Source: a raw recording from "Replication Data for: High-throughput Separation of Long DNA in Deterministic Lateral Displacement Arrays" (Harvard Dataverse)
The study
The authors drive stained DNA of different lengths by pressure through PDMS micropillar arrays (deterministic lateral displacement, meant to shift larger objects sideways) and test how length, concentration, flow speed and array geometry affect its lateral position. There are no cells or enzymes; transport is passive.

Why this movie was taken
It is one of many recordings, at inlets and outlets and several pressures, comparing two devices with different row shifts. This one is the inlet of device 1 (row shift 1/50, gaps 2.8 µm, pitch about 18 µm) at 500 mbar, mean speed in the gaps about 4.1 mm/s. Purified phage T4 DNA (166 kbp, 2.3 µg/mL; 0.9x TE with Pluronic) is fed along one side, beside DNA-free buffer. Flow is bottom to top (inferred). Grey is widefield fluorescence of YOYO-stained DNA; pillars are unstained. 10x, 1.6 µm/pixel. 220 consecutive frames, 51.7 ms apart (50 ms exposure), are the 24.27-35.60 s excerpt of a 60 s recording; flow start is unknown. DNA travels over half a pitch per frame, so it is blurred and pattern motion may be aliased. Contrast is fixed (gamma 0.7), with light smoothing; brightness is not comparable between movies.

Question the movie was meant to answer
How is the DNA distributed across the array width at the inlet, and does this change over time?

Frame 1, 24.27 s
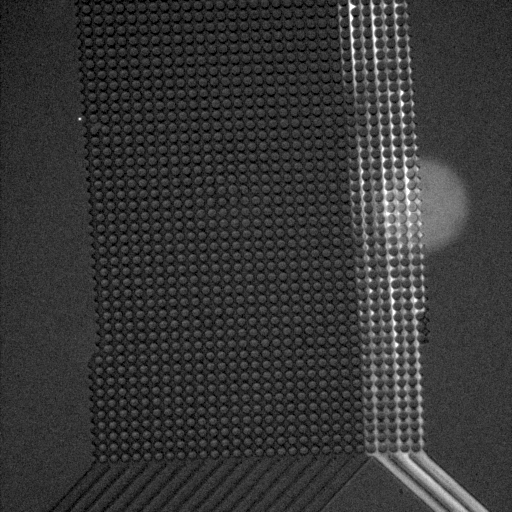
The system is a passive flow sorter for single DNA molecules. Pressure drives YOYO-stained T4 DNA and DNA-free buffer side by side, at low Reynolds number, through pillars whose rows step sideways by 1/50 of a pitch. Rigid-sphere rules put the critical size near 0.6 µm. A relaxed 166-kbp coil is known to exceed a micrometre, so it should be bumped along the pillar lines. But DNA is soft: at millimetres per second, shear and extension in the gaps deform it far faster than it can relax (about a second for T4), so stretched, interacting molecules may behave unlike spheres. This recording tests where the DNA enters across the array, and whether that stays fixed.

The device is already carrying DNA. The feed channels deliver it to the sample side, where it fills five strong inter-pillar lanes and a weak edge lane beside the buffer; the other buffer lanes remain dark. One more lane carries DNA farther downstream, but the band has not spread. About ten rows in, both array walls step sideways by one pitch, opening a lane at the sample-side wall and ending one at the buffer-side wall, probably the designed way to keep a tilted array inside its channel. The sharp border fits diffusion being negligible during transit. Within the band, narrow bright lanes alternate with weaker ones from the entry on and change strength along the flow, which hints at local concentration differences, though one frame cannot show whether they move. The round glow beside the band extends beyond the array, so it is probably optical, and extra brightness there should not be counted as DNA.

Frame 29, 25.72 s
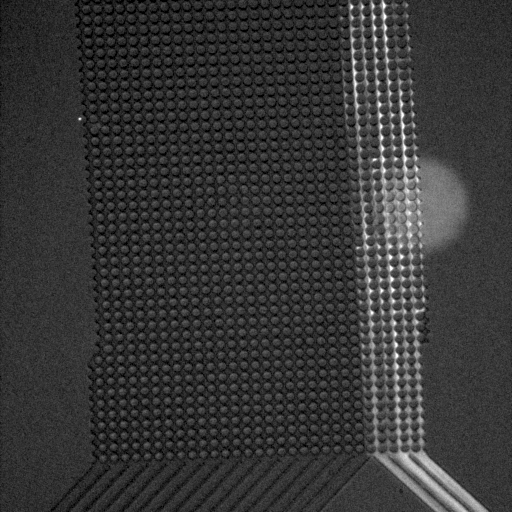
The T4 DNA keeps its place across the array while its distribution within the sample band keeps changing. The border with the buffer stays within about one lane, and only a weak outer lane fills and fades along it. Inside the band, the bright lanes repeatedly break up and re-form in different positions: downstream, those now strongest differ from those at the start. Some switch on abruptly partway along, and short bright bridges appear between successive pillars, where DNA may be crossing lanes or collecting briefly in slow liquid.

The array itself probably generates most of the unevenness: lane strength varies by about 10% in the first rows but by about 30% some thirty rows on, while the feeds vary only slightly. Stretched DNA stores elastic stress that could destabilise the flow and gather molecules locally. In other pillar arrays long DNA forms concentration waves, and in square arrays DNA collects and is shed between pillars (PMC10893274), though at about 400 µg/mL, far more than here. Transient snagging on pillars is an alternative. Changes between widely spaced frames cannot establish speed or direction of pattern travel. The bright hook at the sample-side wall marks the wall step: DNA turns around a pillar there to enter the newly opened lane, while the lane's first cells stay free of DNA.

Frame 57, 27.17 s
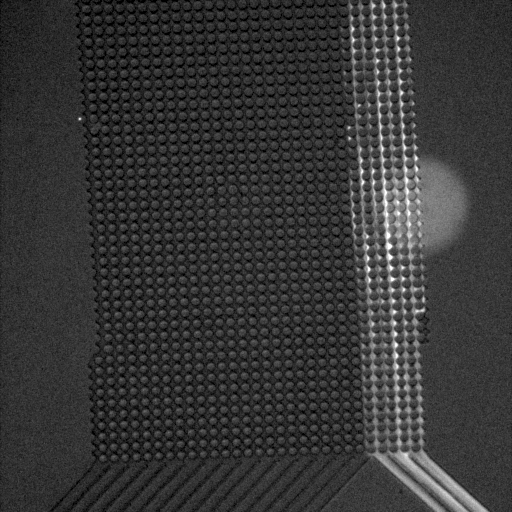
The T4 DNA is still rearranging inside a nearly fixed band, with no sign of settling into a steady set of lanes. The bright lanes end, restart and swap strength within about a quarter of a second, shorter than T4's known relaxation time of about a second, so stretched coils probably meet the next disturbance before they recoil.

The bridges between pillars mostly appear at new sites and last only one or two frames, about 0.05-0.1 s, even where the same pillar is visited again. That argues against permanent snags but leaves brief holding in the slow liquid between pillars possible. Only the hook at the wall step stays in one place, as expected if all DNA entering the added lane must turn there.

At the buffer border, DNA now shows as a short bright stretch in the outermost lane, only a few pillars long. These patches are more abrupt than diffusion, which would blur the edge evenly; they could be local sideways displacement or DNA bunched along its own lane. The feeds remain comparatively steady, so the array still looks like the main source.

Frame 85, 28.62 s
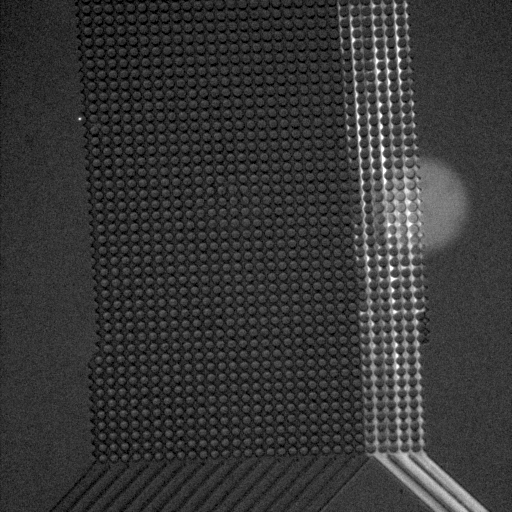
The T4 DNA keeps switching how much of it travels along the buffer border. The outermost lane far downstream, patchy before, is now a continuous strand over roughly the last third of the visible array, but it filled and faded on the way, so this is a fluctuation and not steady widening.

That lane traces back along the tilted pillar line to the weak edge lane at entry, so "escape" would be the wrong word: DNA there may simply have been bumped along its own lane. DNA following the mean flow should gradually leave that lane toward the sample side. Where the lane dims and then brightens abruptly partway along, DNA may have been pushed outward, or DNA-rich and DNA-poor stretches may be passing along it; views this far apart cannot tell these apart.

The first rows stay comparatively even and the other buffer lanes dark, consistent with a disturbance, perhaps elastic, building up within the array.

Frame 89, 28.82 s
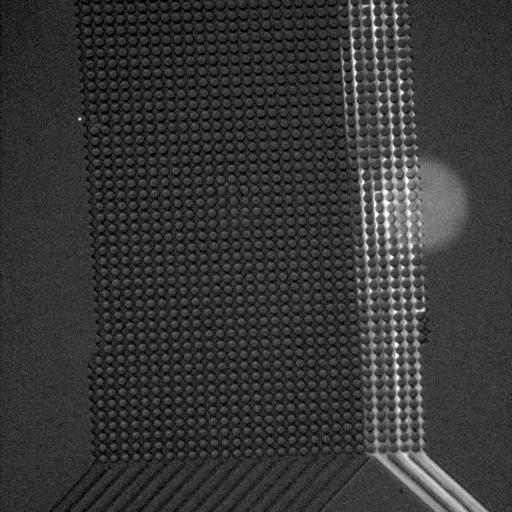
The T4 DNA fluctuations move downstream. Along the buffer border, the earlier outermost strand largely clears and a new DNA-rich stretch replaces it. Its leading end first shows as a short stub about halfway along, then advances by four to six rows per frame, and the DNA-poor patches inside the border keep a similar pace. That is roughly 1.4-2 mm/s. Liquid at 4.1 mm/s in the gaps should average about 1.4-1.5 mm/s along a lane, because it slows in the wider spaces between them, so carriage by the liquid explains this pace well, although aliasing is not excluded.

The new strand's ends fade over about three to seven rows, as expected if it slides some five rows during each exposure. Fixed diversion sites would leave sharp, stationary ends, so the abrupt dimming and brightening along this lane is better read as DNA-rich stretches passing through. What bunches the DNA is not visible; elastic stress carried by stretched molecules could do it.

The feeds and first rows remain comparatively even, and the hook at the wall step stays put.

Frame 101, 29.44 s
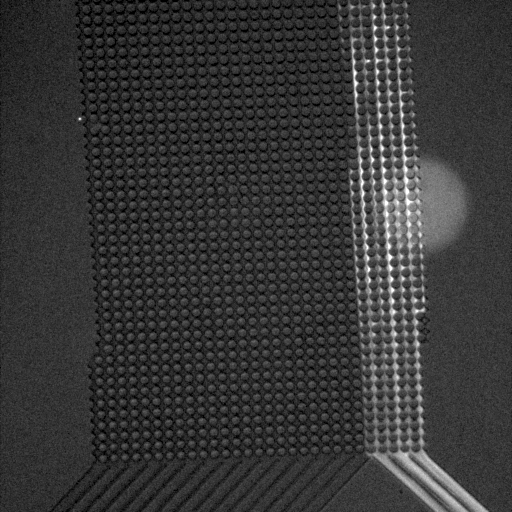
The T4 DNA keeps refilling and emptying the buffer-side lane in pulses, and the border itself has not spread. The earlier edge strand has cleared, further DNA-rich stretches have followed, and two are now present at once. One runs from the entry rows to well past halfway and stops within a few rows. The other is a faint stretch at the downstream end, and about nine nearly empty rows lie between them.

Only part of this empty section lies beside a strong strand in the next lane inward; the rest lies beside a DNA-poor stretch there. Exchange across one pillar line is therefore possible but does not account for the gap, and DNA bunched along each lane is at least as likely. The continuous upstream stretch, some 300 µm long including motion blur, follows its tilted lane, as bumped DNA should.

The ends shift downstream from frame to frame, by roughly four to seven rows, so DNA-rich and DNA-poor stretches still appear to be carried along by the liquid. Bridges still appear at new pillars, while the feeds and first rows stay comparatively even, which keeps an instability arising within the array the leading explanation.

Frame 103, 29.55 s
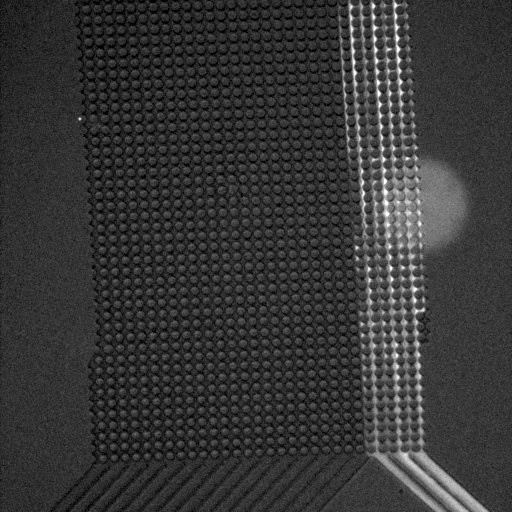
The T4 DNA in the buffer-side lane is now moving downstream as a discrete packet. The front that ended abruptly beyond halfway advances six to seven rows in one frame, and by the next it has left the downstream end of the view. The rear end, once the strand separates from its supply, shifts by a similar amount, leaving about six nearly empty rows. With both ends shifting alike, translation is the simplest match. It implies roughly 2-2.5 mm/s, somewhat faster than my earlier estimate and plausible for liquid near the lane centres, though aliasing remains possible. The sharp end seen before was therefore the front of a travelling DNA-rich segment.

Behind the packet, DNA remains fairly strong one lane inward, and a short new stub appears farther upstream at the border. DNA may be crossing that pillar line here, or the two lanes may simply be bunching independently; elastic stress could drive either. The border and feeds hold steady.

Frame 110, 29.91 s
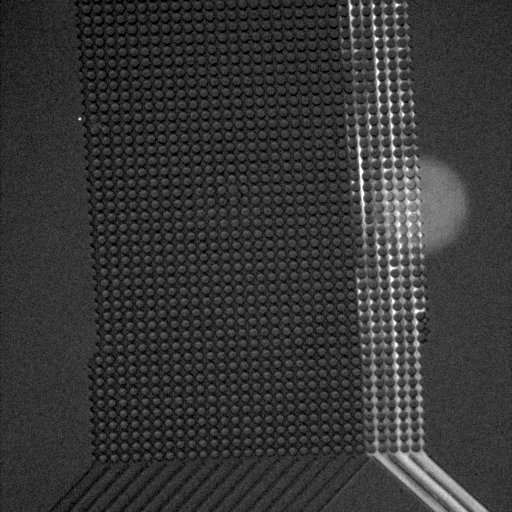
The T4 DNA now travels as separate dense segments in more than one lane, so the instability is not confined to the buffer border. A segment near the middle of the band advances about five rows per frame through the later part of the interval, staying in its tilted lane as bumped DNA should. Behind it, a second segment, about eight rows long including exposure blur, forms one lane in from the border and advances at the same pace, with a DNA-poor gap ahead of it. A short bridge lies between the two as the second appears, suggesting that DNA shifts sideways and is then carried along.

The shared pace, about 1.7 mm/s, and the segments' recognisable shapes favour carriage by the flow and make aliasing less likely; my last estimate of 2–2.5 mm/s now looks somewhat high. Elastic stress remains a plausible, unmeasured cause of the bunching.

The outermost lane has largely emptied again, while the border, feeds and first rows hold steady.

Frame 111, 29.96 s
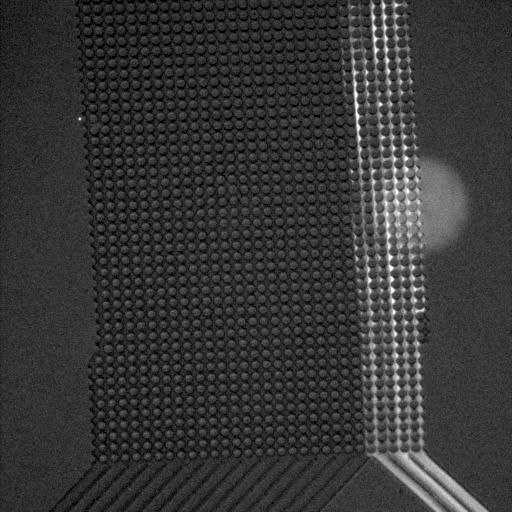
The T4 DNA segment one lane in from the buffer border has moved downstream almost intact, so it behaves as a travelling packet of concentrated DNA. Its dense core has advanced five to six rows and stayed in the same tilted lane, still narrow against that pillar line. This is about 2 mm/s, so the 1.7 mm/s in my last note is better read as part of a 1.7-2 mm/s range. Both ends shift by similar distances, which favours carriage by the flow over a fixed snag.

Behind the packet, its lane has thinned, while DNA has strengthened in the next lanes inward and a short bridge joins two of them near the packet's tail. Local sideways shunting, probably driven by elastic stress from stretched molecules, could explain that alternation, though uneven DNA arriving from upstream could contribute.

The short strand ahead has left the view. The border, feeds and first rows remain steady, so DNA is being redistributed within the band, not spreading.

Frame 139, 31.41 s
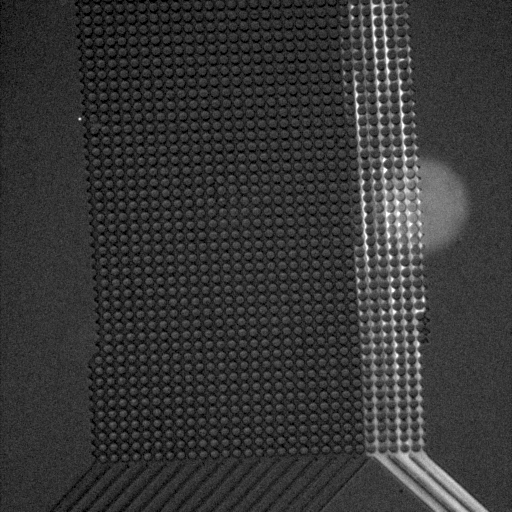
The T4 DNA keeps redistributing among the lanes without settling, even over an interval longer than its known relaxation time of about a second. The lane just inside the buffer border empties and refills, and now carries two dense strands, each about seven to eight rows long (roughly 130 µm) with a DNA-poorer stretch of about three rows between them. Motion blur accounts for much of that length, so length alone does not show how many molecules a strand holds. The feed concentration does: 2.3 µg/mL is about one T4 molecule per 80 µm³, so one lane holds nearly two molecules per row for every micrometre of channel depth. The strands are therefore collective concentrations, as expected if stretched molecules interact through the liquid.

The lane near the sample-side wall also strengthens downstream, and a bridge appears briefly deep inside the band. The feeds and early rows remain comparatively even, which still favours an instability within the array, probably elastic. Across most of these views a packet would leave the array unseen, but between the last two frames both strands shift about four to six rows, the same pace as before. The border holds: the DNA fluctuates inside a stable inlet band.

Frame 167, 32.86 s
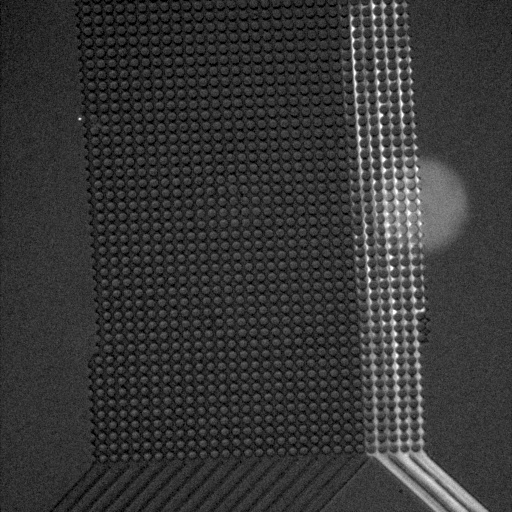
The T4 DNA keeps fluctuating within its band, and the lane just inside the buffer border is often among the densest. That lane thins downstream, refills, becomes patchy again, then carries a strand about fourteen rows long, near 250 µm. Part of this preference comes with the feed, because that lane is already stronger than its inner neighbour in the first rows. In other arrays, lasting stripes along the flow were likewise put down to the sample and to focusing in the inlet channels (PMC10893274). Bumping along the tilted pillar line probably then keeps the DNA in its lane, while the instability sets when it thickens.

At the earlier estimate of about 2 mm/s, DNA crosses the visible array in roughly 0.4 s, so its molecules were probably replaced several times over this interval. The recurring strand must be rebuilt from fresh DNA, which argues against one lingering clump. That transit is also shorter than T4's known relaxation time, so elastic stress could accumulate from pillar to pillar.

Brief bridges again appear at new pillars, near the border and deeper in the band. A mid-band lane now strengthens slightly within about six to eight rows of entry, so "even early rows" should mean only the first few. The feeds and border hold steady.

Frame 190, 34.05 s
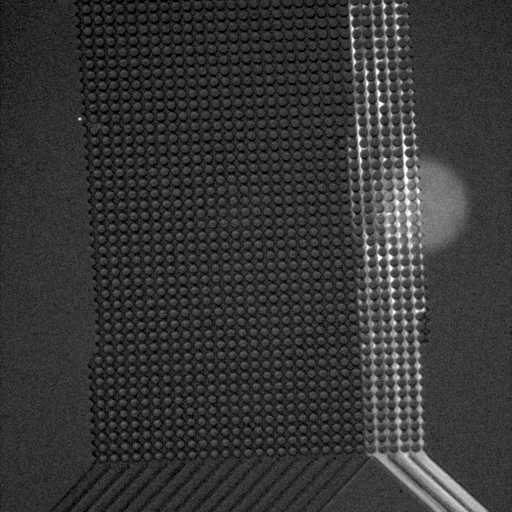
The T4 DNA alternates between dense, strongly laned stretches and more even ones along its band. Soon after the last view, a stretch in the downstream half became nearly uniform, with even the outermost lane faintly filled, while DNA stayed strongly laned upstream. That even stretch was poor in DNA: summed over the band it held about a quarter less than average, with a DNA-richer stretch downstream of it, so molecules were bunched along the flow and not merely spread sideways. Strong lanes then returned there. About two-thirds of the way along, dense strands now lie both near the buffer border and near the sample-side wall, with DNA-poorer lanes between them. Neighbouring lanes can thus differ at one level, which could mean sideways exchange or lanes bunching separately. Elastic stress from stretched DNA remains the likely cause, though the flow itself is not seen.

The outermost lane gains a short stub, then a longer stretch, nearly empties, and carries a new faint segment of eight to ten rows. These views are too widely spaced to establish a rhythm.

The feeds, first rows and border remain comparatively steady, and the dense lanes neither settle nor grow progressively. This argues against clogging: the inlet position is stable, but the internal distribution is not.

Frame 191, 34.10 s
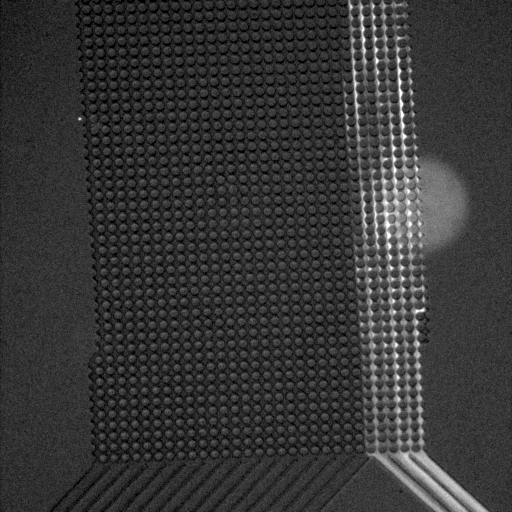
The T4 DNA pattern is carried downstream largely as a unit, so dense and poor regions spanning most of the band move together. The faint segment in the outermost lane shifts about five rows at both its leading and trailing ends, and it brightens. The strand one lane inward and the one near the sample-side wall advance by similar amounts, roughly five to six rows, with DNA-poorer lanes still between them. That is about 1.7-2.1 mm/s, in line with the earlier packets and with carriage by the liquid, since snagged DNA would stay put.

The outer segment gains strength as it travels while the border holds, so DNA is probably still collecting in it, perhaps under elastic stress, though uneven exposure blur could contribute. Behind these strands, the middle of the array becomes more even, and the first ten rows stay within about a fifth of their usual strength in every lane. New dense strands must therefore take shape farther in, as older ones move on. The feeds stay steady.

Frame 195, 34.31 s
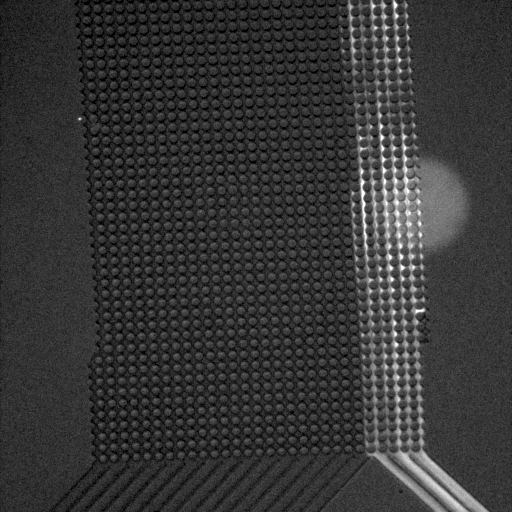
The T4 DNA has replaced its previous lane pattern: the old dense strands leave downstream, a more even stretch follows, and strong lanes then form again around the middle of the array. This evener stretch, a few rows long, is DNA-poor in nearly every lane, and several lanes strengthen together just behind it. Summed over the whole band, DNA there drops to about 60% of its usual amount, so sideways exchange between lanes cannot be the whole picture. DNA must also bunch along the flow, as in the concentration waves of other pillar arrays (PMC10893274), although the feeds still look comparatively steady.

Just inside the buffer border, a dense strand gains length and strength over three frames as it moves. Its densest part shifts by about six to eight rows in the last frame, much like earlier packets, so DNA is being gathered into it, perhaps by elastic stress, while the liquid carries it along. The outermost lane refills beside it, and that segment's front also advances several rows, while the border holds.

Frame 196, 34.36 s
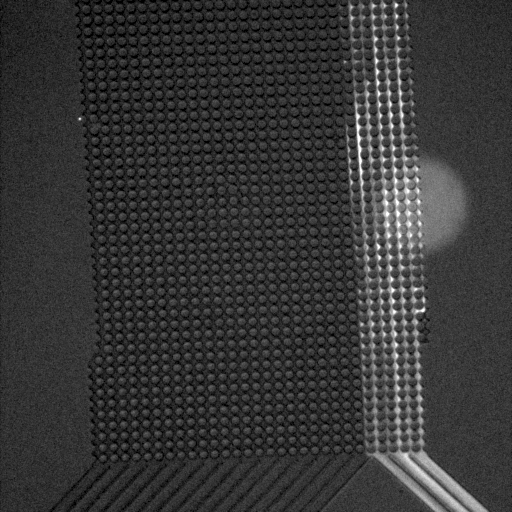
The dense T4 DNA strand just inside the buffer border is swept on downstream, along with the fainter strand in the outermost lane. Both leading ends advance about six rows in one frame, roughly 2 mm/s, matching earlier packets.

The DNA-poor stretch ahead moves downstream by a similar amount and still spans nearly the whole band, and mid-band lanes strengthen behind it, so much of the band travels together. The earlier bridges beside the strand are gone, while DNA behind it has thinned in its own lane. This fits DNA being concentrated as it travels along its tilted lane, probably by elastic stress setting where it bunches and the liquid doing the carrying.

Just past the wall step, a second bright bridge appears two rows beyond the hook, so DNA is also turning into, or collecting beside, the added wall lane there. The feeds, first rows and border hold steady.

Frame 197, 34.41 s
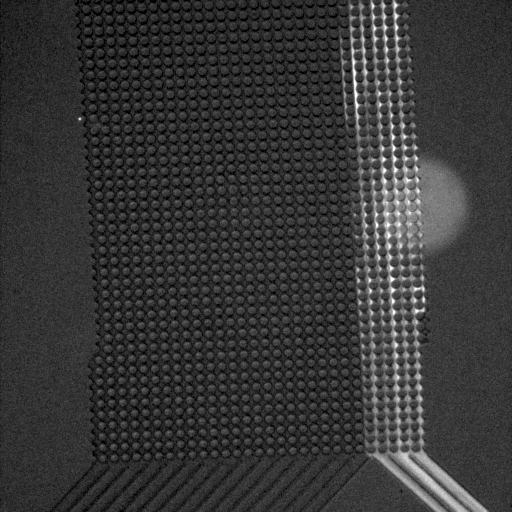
The paired T4 DNA strands along the buffer border keep travelling downstream. The one just inside the border and the fainter one in the outermost lane both shift by about six to eight rows, and their trailing ends move with their dense parts. That is roughly 2.1-2.8 mm/s, at or above the top of my earlier range. The pair stays side by side, each strand keeping to its tilted lane, as expected if liquid carries DNA already bunched upstream.

In their wake, the border lanes become DNA-poor for several rows, so the two lanes thin together as they thickened together. Behind that gap, DNA strengthens in the lanes near the border, and small spurs appear at pillars along the edge. Another round of concentration is therefore probably starting there, perhaps driven by elastic stress, though arrival of DNA already bunched upstream would look similar. The feeds, first rows and overall border hold steady, and the second bridge beside the wall step persists for this frame.

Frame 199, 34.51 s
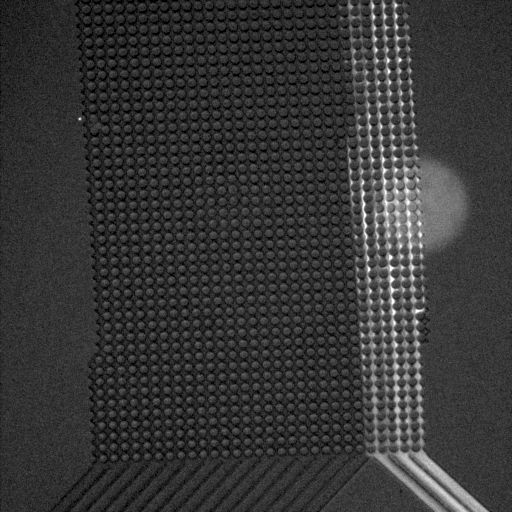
The T4 DNA has completed another round of concentration: the paired border strands are swept out of view and a new pair replaces them farther upstream. The old dense strand's rear moves about six rows in the first frame, roughly 2 mm/s, and by the next it is gone.

The new outermost strand follows from the small edge spurs. Its front advances about five to six rows in each frame, the same pace as the departing pair, and it strengthens as it goes. Beside it, the lane just inside the border goes from patchy to a dense strand about seven rows long within one frame, also farther downstream than the weaker stretch it grew from. DNA therefore thickens into strands while it is being carried, with no sign that it waits at one place; elastic stress between stretched molecules could draw it together, though the forces are not seen.

A short bridge joins mid-band lanes upstream. The second bridge beside the wall step has gone, so that diversion was transient. The feeds, first rows and overall border hold steady.

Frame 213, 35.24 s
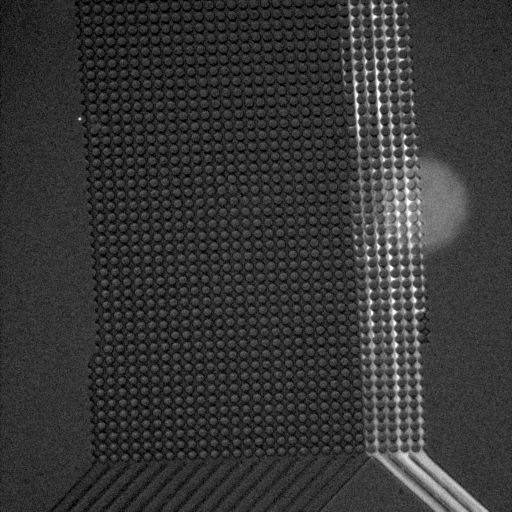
The T4 DNA has been replaced once or twice across the visible array, yet the same kind of pattern returns. Dense strands leave downstream by about 34.8 s and a more even stretch follows. DNA then concentrates again just inside the buffer border, forming a long strand by 35.1 s. By now strands run side by side in the downstream part, each some 130-200 µm long and ending upstream at nearly the same level. The lane between the two brightest looks weaker only because it is usually the weakest of the strong lanes: compared with its own average it is enriched nearly twofold. Three neighbouring lanes have therefore thickened together, which favours bunching along the flow over exchange between lanes here; elastic stress in stretched DNA could cause it.

At about 2 mm/s a strand leaves the array within 0.4 s, so widely spaced views cannot follow single packets. About half a second separates the two similar patterns, but one repeat is not a rhythm.

Brief bridges recur mid-band, and the hook at the wall step dims and brightens without vanishing. The feeds and first rows stay comparatively even, and the border has not widened.

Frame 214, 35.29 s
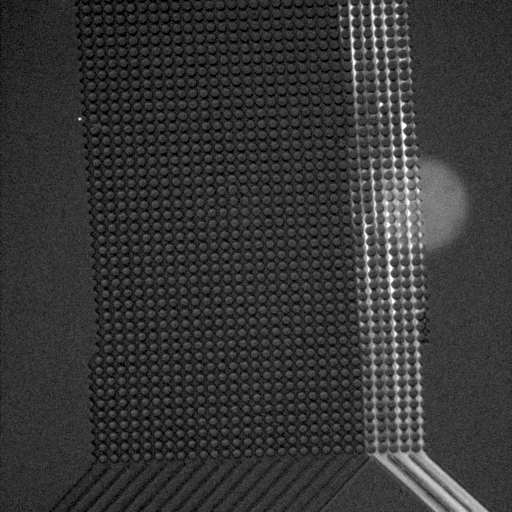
The T4 DNA strands near the buffer border are carried downstream, and their wake shows that bunching along the flow does not always span the whole band. The strand just inside the border moves its trailing end about five rows, roughly 1.7 mm/s, as the liquid carries it along its tilted lane. The inner strand shifts by a similar amount and weakens slightly, leaving a dense spot near its former tail, so a little DNA may be held there briefly.

Behind them three neighbouring lanes near the border are DNA-poor together, yet at the same level a strand near the sample-side wall advances four to five rows and strengthens. Groups of neighbouring lanes can therefore bunch at different times.

Farther upstream, a new strand just inside the border ends abruptly. A bright bridge around one pillar at its front links it to a narrower strand that begins one lane inward, so DNA is probably crossing toward the sample side there, the direction in which liquid gradually leaves the tilted lanes. Elastic stress could drive the crossing. The hook at the wall step dims; feeds, first rows and border hold steady.

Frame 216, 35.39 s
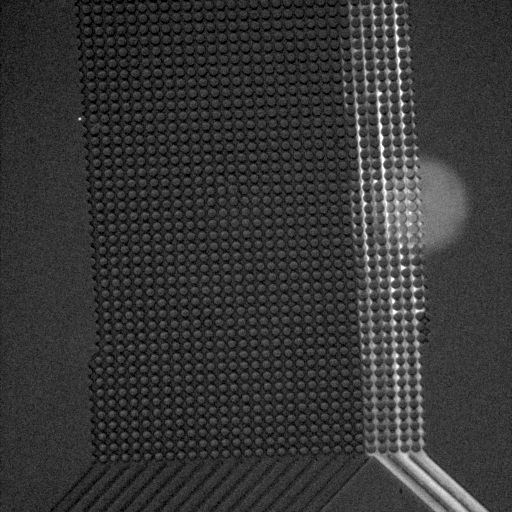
The new T4 DNA strand just inside the buffer border is carried downstream from where it appeared. Its front advances roughly four to five rows, then six to seven (about 1.6-2.4 mm/s), and by now it forms a dense strand about 12 rows long, near 200 µm. The bridge that marked its start is gone from its pillar, so DNA was not simply snagged there.

A mid-band strand, with a sharp front, travels at a similar pace two lanes inward. DNA between the two is weaker, and lanes toward the sample-side wall lose contrast at the level of their rear parts. That fits sideways redistribution, probably from elastic stress in stretched molecules, though the optical glow limits the comparison near the wall.

Behind them, short bridges appear at several pillars deep in the band, and the wall hook brightens at the same level. The next round of lane switching may be starting there. The older border strand has left; the border, feeds and first rows stay steady.

